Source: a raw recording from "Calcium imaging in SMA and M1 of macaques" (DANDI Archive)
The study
The authors expressed the calcium indicator GCaMP6f from AAVs, mainly in projection neurons, in deep layers of the supplementary motor area (SMA) or primary motor cortex (M1) of four rhesus macaques, and imaged them through an implanted gradient-index lens with a head-mounted one-photon miniscope, at rest or during arm reaching. They ask how activity differs between these conditions and whether cells are active in synchrony or in sequences.

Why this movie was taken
It is one of many recordings, here M1 of awake male macaque U, 4 years old, at rest with no task or stimulus. GCaMP6f brightens as calcium rises with firing. Left: raw fluorescence, mostly out-of-focus glow. Right: same field as dF/F, band-passed to remove glow, above each pixel's 25th percentile, black 0 to white +2.3% (asinh scale); fine speckle is noise, and tissue movement can outline vessels or steady spots. The clip is 150 frames, 0 to 29.8 s, about 0.2 s apart (raw frames 1-300 of 12052, two averaged per frame, pixels binned 4x4), placed around one randomly chosen event from the authors' table. No motion or bleaching correction was made for this clip; spatial scale is not recorded; the view may be rotated or mirrored.

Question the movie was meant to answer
Which spots, if any, change in brightness at rest, when and where, and do any changes coincide or look like tissue movement?

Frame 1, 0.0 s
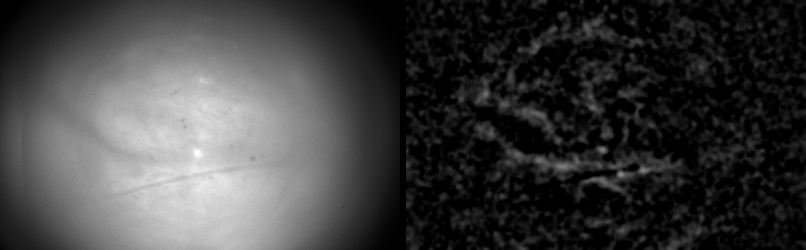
This is the primary motor cortex of an awake, resting macaque, where deep-layer projection neurons, probably including layer 5 pyramidal cells, carry motor output to other brain areas and the spinal cord. When such a cell fires, calcium enters through voltage-gated channels and binds GCaMP6f. In other work the signal rises within about a tenth of a second and fades over several tenths or longer as calcium is pumped out, so a burst should appear as a compact flash with a fast rise and slower decay. Without a task, the recording asks whether these neurons fire spontaneously, and whether they do so separately or together.

At this moment no neuron shows a convincing transient. One compact bright body near the centre and a fainter one above it stand out from the diffuse glow in the raw view; they may be strongly labelled somata, but steady brightness is not evidence of firing. Blood vessels cross the tissue as dark bands, since haemoglobin absorbs light. The strongest dF/F signals trace these vessels as elongated, paired light and dark edges, which fits tissue displacement or a change in vessel calibre better than spiking. A weak dF/F spot beside the central body could be calcium, but it shares the moment with those edges, so motion may explain it.

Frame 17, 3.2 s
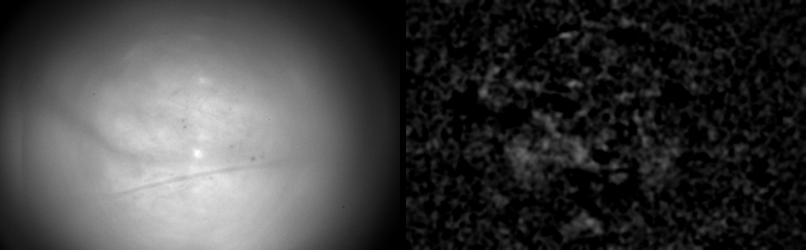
The tissue in this patch of motor cortex is settling slowly, and no neuron gives a clear, isolated calcium transient. The weak dF/F spot on the rim of the central bright body is strongest between about 0.4 and 1.0 s, then fades by 2.2 s and is dark by 3.2 s. That time course could suit a GCaMP6f burst. However, the spot sits at the body's edge, as expected if a steadily bright soma were displaced, and the whole field is drifting one way by about 2% of a soma's width over these seconds. Motion is therefore the likelier cause, though some firing cannot be excluded. A second faint spot just above the body, clearest from 0.8 to 1.8 s, fades more slowly; it could be leftover calcium in another cell.

The vessel-edge signals rearrange through 2.6 s and have largely subsided by 3.2 s, leaving a weak, diffuse brightening beside the central body where the vessels converge. It is too broad for one soma. Possible sources are out-of-focus neuropil calcium, a local fall in blood absorption, or a focus shift. A slow drift cannot by itself redraw the edges from frame to frame, so changing blood content probably contributes to them.

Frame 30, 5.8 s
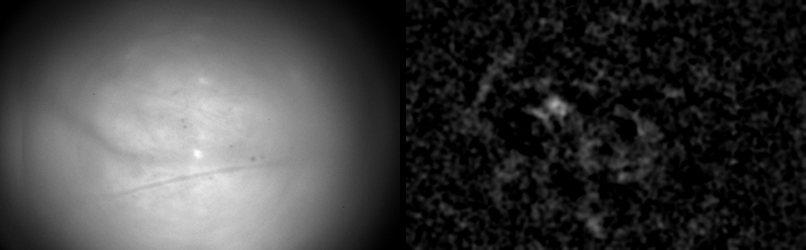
A neuron above and to one side of the central bright body has probably just fired: by 5.8 s a compact, roughly soma-sized dF/F spot has appeared there, absent as a round spot at 5.4 s. Its shape and rise within about 0.4 s fit a burst admitting calcium to GCaMP6f, and no bright resting body lies there in the raw view for movement to shift. An inactive cell with low calcium could be nearly invisible in the glow. The case is still provisional, because elongated signals flickered close by at 3.6, 4.0 and 5.4 s. A decay in place over the next second would support firing.

Blood in the vessels is probably changing around it. The edge of the broad oblique vessel brightens at 3.6 to 4.4 s, fades by 5.0 s and weakly returns at 5.4 s, and the thin vessel lights up at 4.2 and 4.8 s. The thin vessel becomes less dark at those moments without moving sideways, so fewer red cells absorbing light is likelier than tissue displacement; the slow drift of the first seconds has nearly stopped. A small signal beyond the thin vessel lasts throughout but keeps changing shape, so it is probably vascular too. No second neuron clearly joins the new one.

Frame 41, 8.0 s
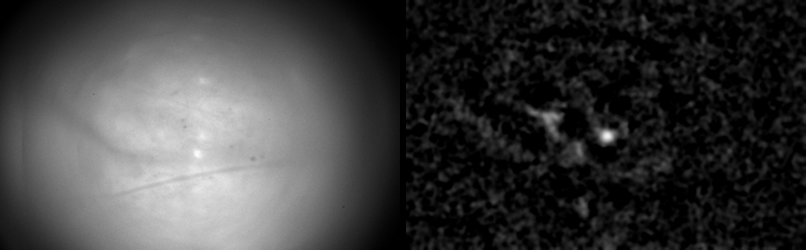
A second neuron, just above the central bright body, has very probably fired. By 8.0 s its soma-sized dF/F spot is strong and compact, though no such spot was there at 7.6 s, and a faint new body now shows at the same place in the raw view. A burst that loaded GCaMP6f with calcium within about 0.4 s is the simplest explanation. Motion alone would have to shift a bright object into a place where none was visible, although an irregular streak flickered nearby at 7.6 s. The coming decay will test this.

The earlier candidate neuron has very probably fired as well. Its spot peaked at 6.0 s, round and about as strong as the second neuron's is now, stayed in place through 6.2 s and had largely faded by 6.6 s. A decay time near 0.3 s suits GCaMP6f after a short burst. The vessel-edge signals that rose at 6.2 s do not undermine this, because the tissue itself moved by no more than about 1% of a soma's width. At 8.0 s a branched, irregular patch reappears close by, probably in small vessels. The two compact spots came about two seconds apart, so they give no evidence of synchrony.

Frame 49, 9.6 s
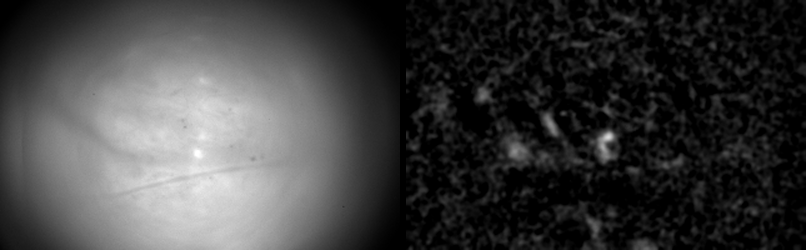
The second neuron's calcium is now clearing, which strengthens the case that it fired. Its dF/F spot peaks at about 8.2 s, stays round and in place, then dims gradually through 9.4 s and is weaker but still visible at 9.6 s. A rise within about 0.4 s followed by a decay of more than a second fits GCaMP6f releasing calcium as pumps remove it, probably after a burst. Tissue movement would not readily produce this, since nearby streaks change shape from frame to frame while the spot holds steady.

The central bright body brightens weakly at 9.0 s and strongly by 9.4 s, but at 9.6 s its signal becomes a curved rim around a dark notch. The soma's total light rises briefly while the body moves by at most 1 to 2% of its width, too little to explain the rise. A small burst is possible; blood changing in a small vessel over or beside the soma could also draw the rim, so this is not good evidence of co-firing. A diffuse patch on the oblique vessel strengthens over the same moments as that vessel darkens less, which suggests fewer red cells there. A source cut off by the field's lower edge also begins to brighten at 9.6 s.

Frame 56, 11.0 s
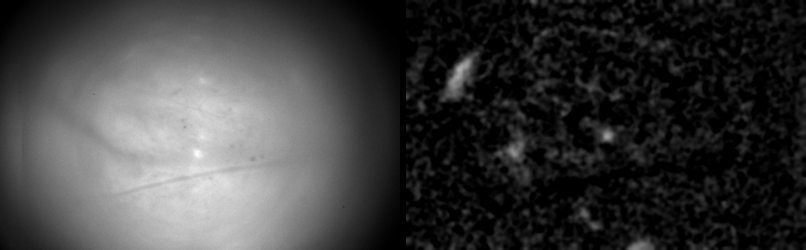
A source at the field's lower edge has probably fired: it brightens from about 9.4 s, peaks at 10.0 s and then fades in place through 11.0 s. That quick rise and slower decay suit calcium loading and clearing in GCaMP6f, though the source is cut off, so it could be a soma or part of a larger patch.

The second neuron's calcium remains raised about three seconds after it first brightened. Its compact spot just above the central body is clear from 9.8 to 10.4 s, then slightly weaker but still in place at 11.0 s. The earlier reading of one burst simply clearing now looks too simple: GCaMP6f usually fades faster after a brief burst, so the cell probably kept firing at a low rate or fired again. No separate second rise is resolved, and slow calcium clearance is also possible.

The central soma's rim-like signal is largely gone by 9.8 s. The streak near the first neuron vanishes, returns and changes shape between 9.8 and 10.6 s, probably as blood shifts in small vessels. At 11.0 s an elongated patch appears abruptly near the far end of the oblique vessel. The tissue is not moving measurably and no bright body lay there, so another cell may be firing; decay in place would support it. The diffuse patch lower on the vessel returns at the same moment.

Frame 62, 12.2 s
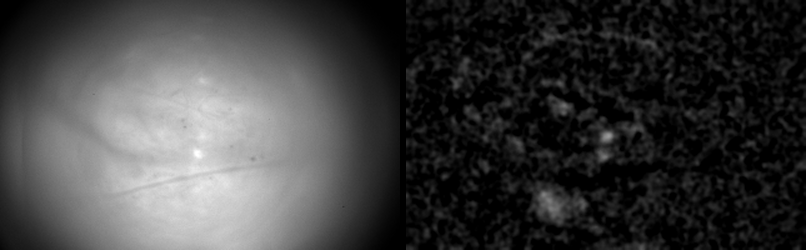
A third compact cell has very probably fired near the far end of the oblique vessel. Its elongated dF/F signal peaks at 11.2 s, then fades in place through 12.0 s and is almost gone by 12.2 s. A rise within about 0.4 s and a decay time near half a second suit GCaMP6f calcium clearance, and the tissue is too still for displacement to produce them. Off-axis blur from the gradient-index lens could stretch a soma this way, though a fainter parallel streak at 11.2 to 11.4 s is unexplained.

The second neuron brightens again at 11.4 s, by roughly half of its remaining signal, and stays raised through 12.0 s, which supports renewed firing. It follows the third cell's peak closely, but one near-coincidence is weak evidence for coordination. By 12.2 s the central soma shows a small spot, too new to interpret. The lower-edge source keeps fading.

Across the thin vessel, a diffuse patch grows from 11.6 to 12.2 s while no vessel outline appears with it. Its broad, edgeless shape and steady rise suggest out-of-focus calcium in a cell or neuropil.

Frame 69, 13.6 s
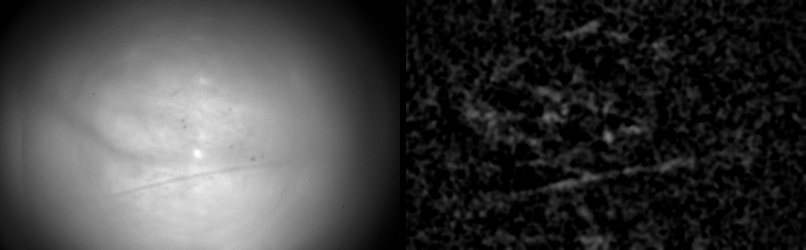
The diffuse patch across the thin vessel now looks more like calcium in an out-of-focus cell or neuropil. It dims in place from 12.2 s, is faint by 12.8 s and is essentially gone by 13.2 s, a smooth decay suited to GCaMP6f, without the sharp edges of a vessel.

The central soma may also have fired a small burst. Its spot becomes compact and strongest at 12.6 to 12.8 s, then weakens and is lost by 13.6 s. This is better evidence than its earlier rim, since neither the soma nor the field moves measurably, though a change in blood over the soma remains possible. The second neuron only declines meanwhile, still faintly raised at 13.6 s, so the two overlap without a shared onset.

Blood content then changes along the vessels: the oblique vessel's edge brightens at 13.2 s and fades by 13.6 s, as the thin vessel lights up along its length. The thin vessel becomes about a tenth less dark without shifting sideways, so fewer red cells absorbing the glow explains this better than tissue movement or neuronal firing.

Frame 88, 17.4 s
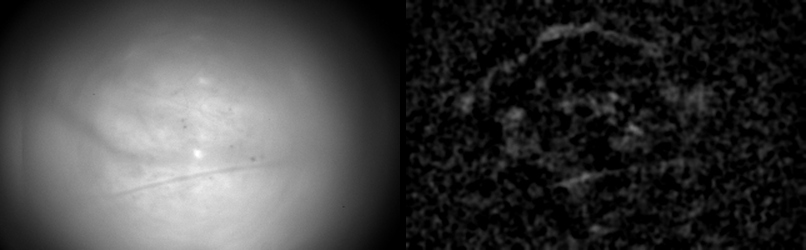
Blood flow dominates this stretch, and no compact neuron gives a transient as convincing as the second cell's. A curved line near the field's upper margin forms at 14.2 to 14.8 s, weakens by 16.2 s and strengthens again by 17.4 s. The thin vessel, dim by 14.2 s, lights up along its whole length at 16.0 s and again at 16.8 s, and keeps a bright segment at 17.4 s. The thin vessel grows less dark each time but does not move, and the field stays still to within about 1% of a soma's width. Varying numbers of red cells therefore fit better than tissue displacement.

The lower-edge source brightens again at 14.0 s and fades slowly over the next second or more, which suggests another burst. The second neuron's calcium returns towards baseline: its spot is weak at 14.2 s, blurs into a vertical streak at 14.8 s and sinks into the background by about 16 s.

A patch on the oblique vessel is compact at 14.8 s, dims, jumps to its strongest at 15.4 s and breaks up after 16.2 s. Such jumps within 0.2 s, on a vessel that becomes less dark as it brightens, suit blood better than an out-of-focus cell. On the opposite side, a broad patch is strong at 14.2 s, faint by 14.8 s and weakly back from 16.8 s, perhaps out-of-focus calcium; this does not establish synchrony.

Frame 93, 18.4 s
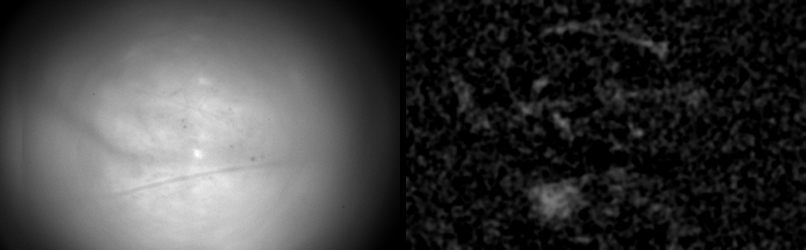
Calcium is probably rising in an out-of-focus neuron, or in a local patch of neuropil, across the thin vessel from the central soma. A broad, edgeless dF/F patch is faint at 18.0 s, clear at 18.2 s and larger and stronger at 18.4 s, where it outshines everything else. Scattering in tissue above or below the focal plane would blur a GCaMP6f signal this way, and the patch has the same place and outline as the diffuse signal that came and went across this vessel near 12 s. It is probably the same source active again. Decay in place would support this; a change in local blood absorption remains possible.

Vascular signals do not track the rise closely: the thin vessel's edge fades at 17.6 s, flashes at 17.8 s and is nearly gone by 18.0 s, before the patch becomes strong. Along the curved vessel near the upper margin, the brightest part travels steadily from 17.6 to 18.2 s, which fits a stretch of blood with few red cells moving through it rather than displaced tissue. An oblique streak near the central soma weakens by 18.4 s and is probably vascular too. No compact soma clearly joins the patch, so nothing here shows synchrony.

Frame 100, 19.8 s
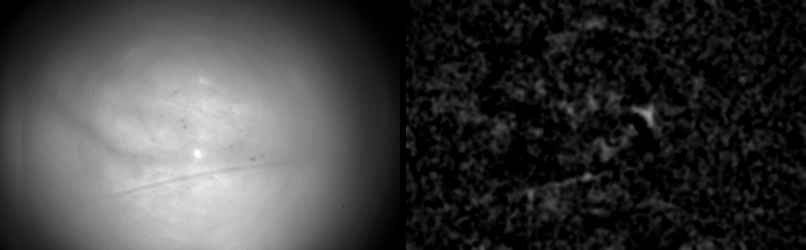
The out-of-focus source across the thin vessel is very probably clearing calcium after a burst or a spell of neuropil activity. Its broad dF/F patch peaks at about 18.6 s, then dims in place through 18.8 and 19.2 s and is barely above background by 19.6 to 19.8 s. A quick rise followed by roughly one second of smooth decay is the outcome predicted for GCaMP6f. The position, outline and decay match the episode near 12 s, so one source was probably active twice, though blur prevents counting cells, and slow changes in blood absorption are not fully excluded.

Blood continues to change separately in the vessels: the oblique vessel's edge flashes at 19.2 s and is gone by 19.4 s, while the thin vessel lights up at 19.8 s. A sharp new signal above and to one side of the central soma appears at 19.6 s and strengthens by 19.8 s, changing from a bar to a wedge beside a dark notch. It lies among the thin, winding vessels there and the tissue is not moving measurably, so uneven red-cell filling is likelier than firing or displacement, and no co-active soma is evident.

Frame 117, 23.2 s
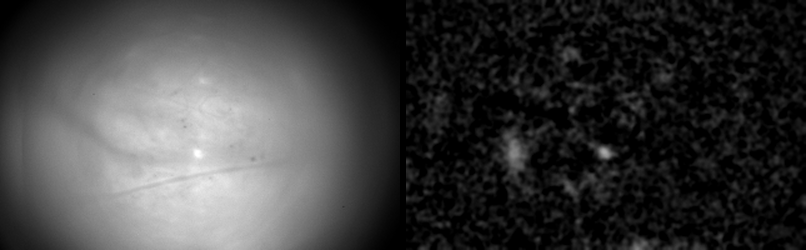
The central soma has probably fired: its dF/F signal is absent at 22.6 s and strong at 23.2 s. The spot is compact, lies squarely on the body and lacks its earlier rim and dark notch, and neither the soma nor the field moves measurably, so a burst loading GCaMP6f fits better than displacement. The same soma also brightened at 20.6 to 21.0 s and faded through 21.6 s, perhaps a smaller burst.

The lower-edge source has fired again too. It rises from 21.4 s, peaks at 21.8 s and declines in place to 23.2 s, the same quick rise and slower fall it showed from 9.6 and 14.0 s, so this cut-off source is probably a recurrently active cell.

The broad patch on the oblique vessel, absent at 22.6 s and strong at 23.2 s, lies where patches flickered at 9.6, 11.0 and 15.4 s. The vessel becomes less dark whenever it brightens there, so a local fall in blood absorption is likelier than an out-of-focus cell. Its near-shared onset with the soma is therefore not evidence that two neurons fired together.

The signal beside the central soma that arose at 19.6 s keeps changing shape along the small vessels through 21.0 s, which supports blood flow. Its strong 21.6 s form fades by 22.6 s.

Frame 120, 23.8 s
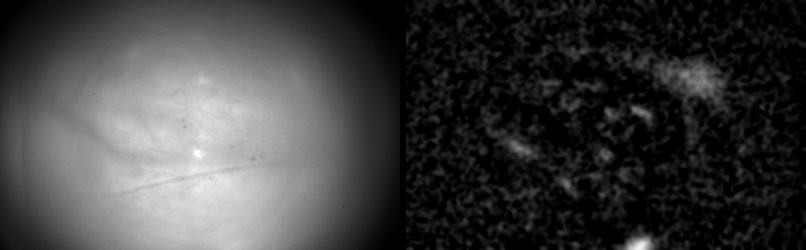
The central soma flickers rather than showing one clean burst. Its dF/F spot weakens at 23.4 s, is brightest at 23.6 s and is faint by 23.8 s. Renewed firing could explain the rise, but calcium release from GCaMP6f would not normally let so large a signal collapse in 0.2 s. Tissue movement does not explain it either, since the soma shifts by only 1 to 2% of its width. Red cells entering a small vessel over the soma could briefly screen its light; that is a guess, and firing stays possible but unproven. The oblique-vessel patch spreads, thins and becomes an oblique streak as a curved contour flashes beside it, as blood redistributing would do.

Two other sources become active almost together. The lower-edge source rises again from 23.4 s and keeps climbing through 23.8 s, on top of calcium left from its 21.8 s peak. A broad, edgeless patch also grows from 23.6 to 23.8 s far from the oblique vessel, beyond the central soma, and is probably out-of-focus neuronal or neuropil calcium. Their onsets are about 0.2 s apart, the closest pairing of likely calcium signals so far, but a single pairing does not establish synchrony. The short bar appearing between them and the vessel at 23.8 s is probably vascular.

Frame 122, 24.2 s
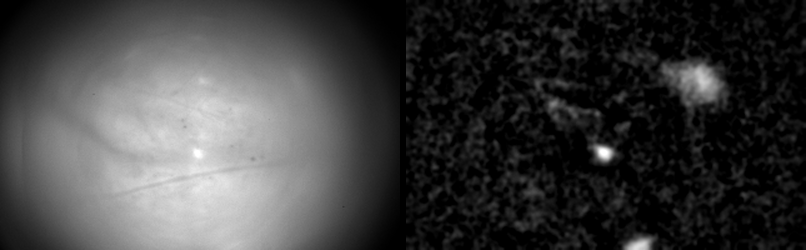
The central soma has probably fired now. Its dF/F spot grows from faint at 23.8 s to clear at 24.0 s and very bright at 24.2 s, staying compact and squarely on the body. The oblique-vessel streak and the short bar disappear by 24.0 s, so the soma brightens as the vascular signals subside, and the field is still; calcium loading GCaMP6f during a burst fits better than displacement. The dip at 23.8 s may then have interrupted a signal that was already real. A focus shift is still possible, and slow decay in place would argue against it.

The broad patch beyond the soma reaches full strength by 24.0 s and holds its place at 24.2 s, supporting out-of-focus neuronal or neuropil calcium. The lower-edge source peaks at 24.0 s and weakens slightly. These two rise side by side over about 0.6 s, and the soma reaches its own peak 0.2 s later. This is the tightest cluster of probable calcium signals in the recording so far. One cluster cannot separate shared drive from chance, so synchrony or a repeatable sequence is not established.

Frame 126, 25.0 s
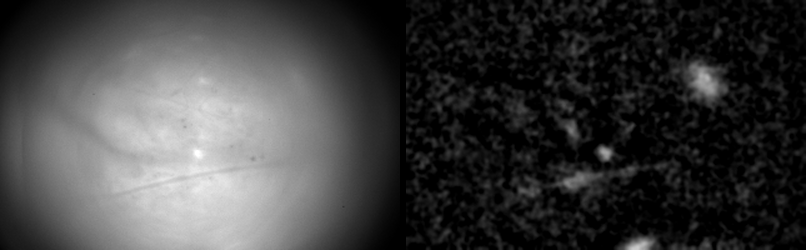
The first neuron, above and to one side of the central soma, has very probably fired again. A round, soma-sized spot appears at 24.4 s in exactly the place that flashed at 6.0 s, and most of it is gone by 24.6 s, leaving an irregular streak nearby. Its decay time of about 0.3 s matches the first event, which suits a short burst in one cell better than displacement.

The central soma is probably clearing calcium after its burst. Its dF/F spot drops from its 24.2 s peak by 24.4 s, partly recovers at 24.6 s, then weakens through 25.0 s while staying compact and on the body. Decay in place over most of a second is what GCaMP6f should show, so firing gains support. The dip and recovery could be another few spikes, but small focus shifts or blood crossing over such a bright soma are as likely.

The broad patch beyond it holds its place and then dims and shrinks from 24.6 s, which fits calcium clearing in an out-of-focus cell or neuropil. The lower-edge source also declines slowly from its 24.0 s peak, as clearing calcium would.

A patch near the thin vessel appears at 24.6 s and by 25.0 s extends along the vessel, which becomes less dark without moving, so altered blood absorption is the likely cause. Four sources have now brightened within about 1.2 s, too few for a firm claim of synchrony.

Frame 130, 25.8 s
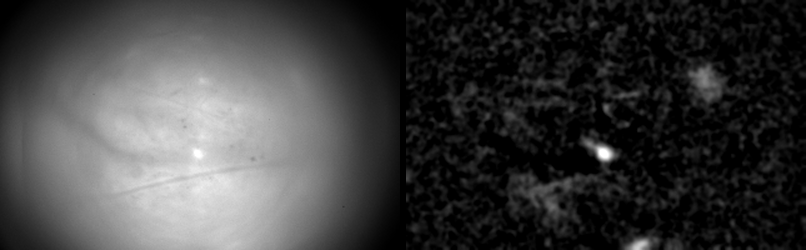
The central soma has very probably fired again, before its calcium had finished clearing. Its dF/F spot climbs from weak at 25.0 s to very bright by 25.4 s and stays there through 25.8 s, compact and squarely on the body, while the thin vessel's edge signal breaks up by 25.4 s. A stepwise rise held on a plateau fits repeated spiking that loads GCaMP6f faster than pumps clear calcium, so the decay noted at 25.0 s was only a pause in a longer active spell. A lasting focus shift of this bright soma could mimic it.

The out-of-focus source across the thin vessel brightens a third time. Its broad, faint patch rises from 25.2 s, peaks at about 25.6 s and is easing by 25.8 s, in the same place as the episodes that peaked at 12.2 and 18.6 s though weaker and more ragged, because vessel signals overlap it. Recurrent calcium in one source is the likely cause.

A short streak lies near the soma at 25.6 s and meets it at 25.8 s; it might be a dendrite, but its changing extent suits a small vessel with uneven red-cell filling better.

The broad patch beyond the soma keeps dimming in place, supporting calcium clearance in an out-of-focus source. It falls as the soma rises, so the two are not synchronous here. The lower-edge source persists.

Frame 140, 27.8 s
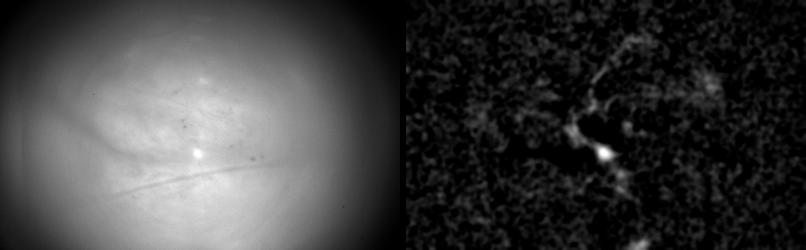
The central soma is probably still firing: its dF/F spot stays compact and on the body for the whole two seconds, weakening slightly at 26.8 to 27.2 s, strengthening at 27.4 s and easing again by 27.8 s. Repeated spikes reloading GCaMP6f would hold calcium up like this. The thin vessel's edge flashes at 26.2 and 26.8 s and fades between while the soma stays bright, so that vessel does not drive its signal. The soma has gained light without moving, while the contrast of the surrounding tissue has changed by only about 2%, which argues against a focus shift without excluding one.

A thin, branching line builds above the soma from 26.8 s and by 27.8 s seems to join it. A calcium-filled dendrite is tempting, but its different stretches brighten at different moments along a fixed winding course, which suits a small vessel whose red-cell content is changing.

The broad patch beyond the soma keeps fading in place, and the lower-edge source now weakens too, both consistent with slow calcium clearance. The diffuse signal across the thin vessel has decayed by about 26.6 s, over the same time as its earlier episodes, which supports calcium clearing; the vessel's outline at 26.2 s is a separate, vascular signal.

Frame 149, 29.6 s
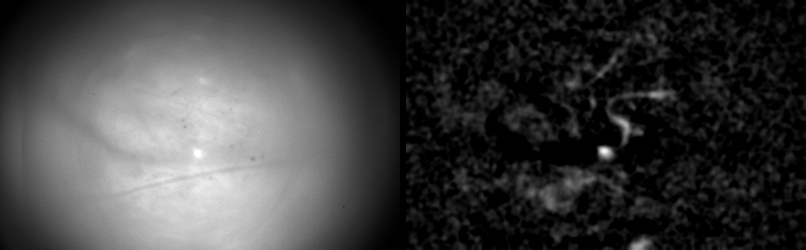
Red cells are probably leaving gaps of plasma as they file through tiny vessels above the central soma. Haemoglobin absorbs light, so a stretch without red cells lets more of the background glow through; capillary blood in mouse cortex also alternates between red cells and plasma (PMC6636997). One bright segment lies high on the winding path at 28.4 s, reaches the bend by 28.8 s and the lower curve by 29.0 s, and meets the soma at 29.2 s. It thus runs the length of a course already traced at 28.0 s in little more than a second, with darkness closing behind it, which fits flow and not a displaced vessel; many earlier streaks on this network probably share the cause. A second looping path also lights up, though its flow direction is unclear.

The soma stays compact and bright whether or not a segment touches it, easing slightly by 29.6 s. Continued firing or slow calcium clearance remains probable, but a lasting focus shift could mimic either.

A small spot beside the thin vessel peaks at 29.0 s and weakens by 29.2 s; it lies on the vessel side of the out-of-focus source, which itself begins to brighten again by 29.6 s. The broad patch beyond the soma has almost faded, while the lower-edge source brightens modestly from 29.4 s; synchrony remains unproven.

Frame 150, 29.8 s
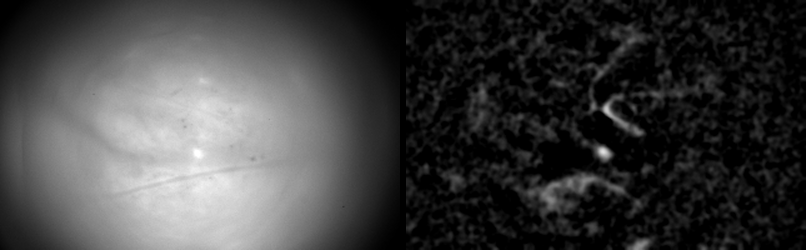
Plasma gaps are probably still passing through the small vessels above the central soma, now by a different route. From 29.6 to 29.8 s the upper arm mostly darkens and the curve down to the soma goes dark. The bend and a side branch leading away stay lit, and the looping upper path now nearly reaches the bend. Redistribution at a junction would explain this, but two frames cannot establish flow direction.

The central soma keeps its place and dims slightly as the vessel segment beside it vanishes, so that vessel does not account for its signal. Slowly clearing calcium or continued firing remains probable, with a focus shift not excluded. The out-of-focus source across the thin vessel is brightening for a fourth time, overlapping the place of its earlier episodes. Part of the signal is now a sharp arc, probably a vessel with altered blood absorption, so calcium and blood are mixed and only a later decay could separate them. The lower-edge source eases after its small rise.

The clip ends with good evidence for spontaneous firing in the first and second neurons, probable recurrent activity at the lower edge and across the thin vessel, probable firing in the central soma, and no convincing synchrony.

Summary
Deep-layer projection neurons of motor cortex can fire without a task. Each burst lets in calcium that GCaMP6f reports as a compact flash, which fades as pumps clear it. Here sparse activity ran on top of blood-filled tissue that, after a slow drift in the first four seconds, stayed still to about 1% of a soma's width. The second neuron, just above the central soma, gave the clearest transient: it rose at 8.0 s, peaked near 8.2 s, brightened again at 11.4 s and was gone by about 16 s, so it probably fired more than once. The first neuron flashed briefly at 6.0 s and again, in the same place, at 24.4 s. A cell near the far end of the oblique vessel very probably fired at 11.0 to 12.2 s. A source cut off by the lower edge rose to a peak at 10.0 s, jumped again at 14.0 s, and peaked at 21.8 and 24.0 s, fading slowly each time. A blurred source across the thin vessel, either an out-of-focus cell or neuropil, peaked at 12.2, 18.6 and 25.6 s and was rising again at 29.8 s. Another, beyond the central soma, rose from 23.6 s and faded over several seconds. The central soma brightened from 24.0 s and remained bright from 25.4 s to the end, probably through repeated spiking. Vessel signals flashed throughout, mainly because the vessels absorbed less light and not because they moved.

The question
The movie answers much of this. Spots do change at rest. The second neuron (8.0 to 11.0 s) is the best case, because its signal arose where no bright body was visible and decayed in place. The first neuron (5.8 and 24.4 s) and the far-vessel cell (11.0 s) are very probable. The lower-edge source (11.0 and 23.2 s), the blurred sources (18.4, 25.0 and 25.8 s) and the central soma (24.2 to 29.8 s) are probable. Only the vessel edges and soma rim of the first few seconds fit tissue movement; later vessel flashes, such as 13.6, 16.0 and 29.8 s, look like changing blood. Most rises were staggered. The exception is 23.4 to 24.4 s, when the lower-edge source, the patch beyond the soma, the soma and the first neuron all brightened within about 1.2 s. With so few events, a cluster like this would not be rare by chance, so synchrony and repeatable sequences are neither shown nor excluded by 30 s.

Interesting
1. A bright segment travels along a winding path above the central soma (28.2 to 29.4 s), and others change route at a junction by 29.8 s. They are probably plasma gaps between red cells, showing uneven capillary flow. I am fairly sure, because the segment moves steadily and the tissue does not. Faster imaging with a labelled plasma dye, or recording at a calcium-independent wavelength, would test this.

2. The central soma is bright even at 0.0 s, yet its dF/F stays raised for over four seconds late in the clip. It could be a tonically firing cell, or one with heavy expression and impaired calcium handling. Confidence is moderate that calcium rose: the soma gains light without moving while the surrounding tissue's contrast changes by only about 2%, but a focus shift is not excluded. Motion-corrected traces over the full recording, a calcium-independent co-label and later histology would help separate these.

3. The blurred source across the thin vessel brightened at 12.2, 18.6 and 25.6 s, six to seven seconds apart, and began again after about four. It could be one deep neuron or a neuropil patch driven by shared input. Confidence is moderate to good that calcium contributes and that the first three episodes share a source; four events cannot show a rhythm. Source extraction with blood-absorption correction, or two-photon imaging at several depths, could tell.

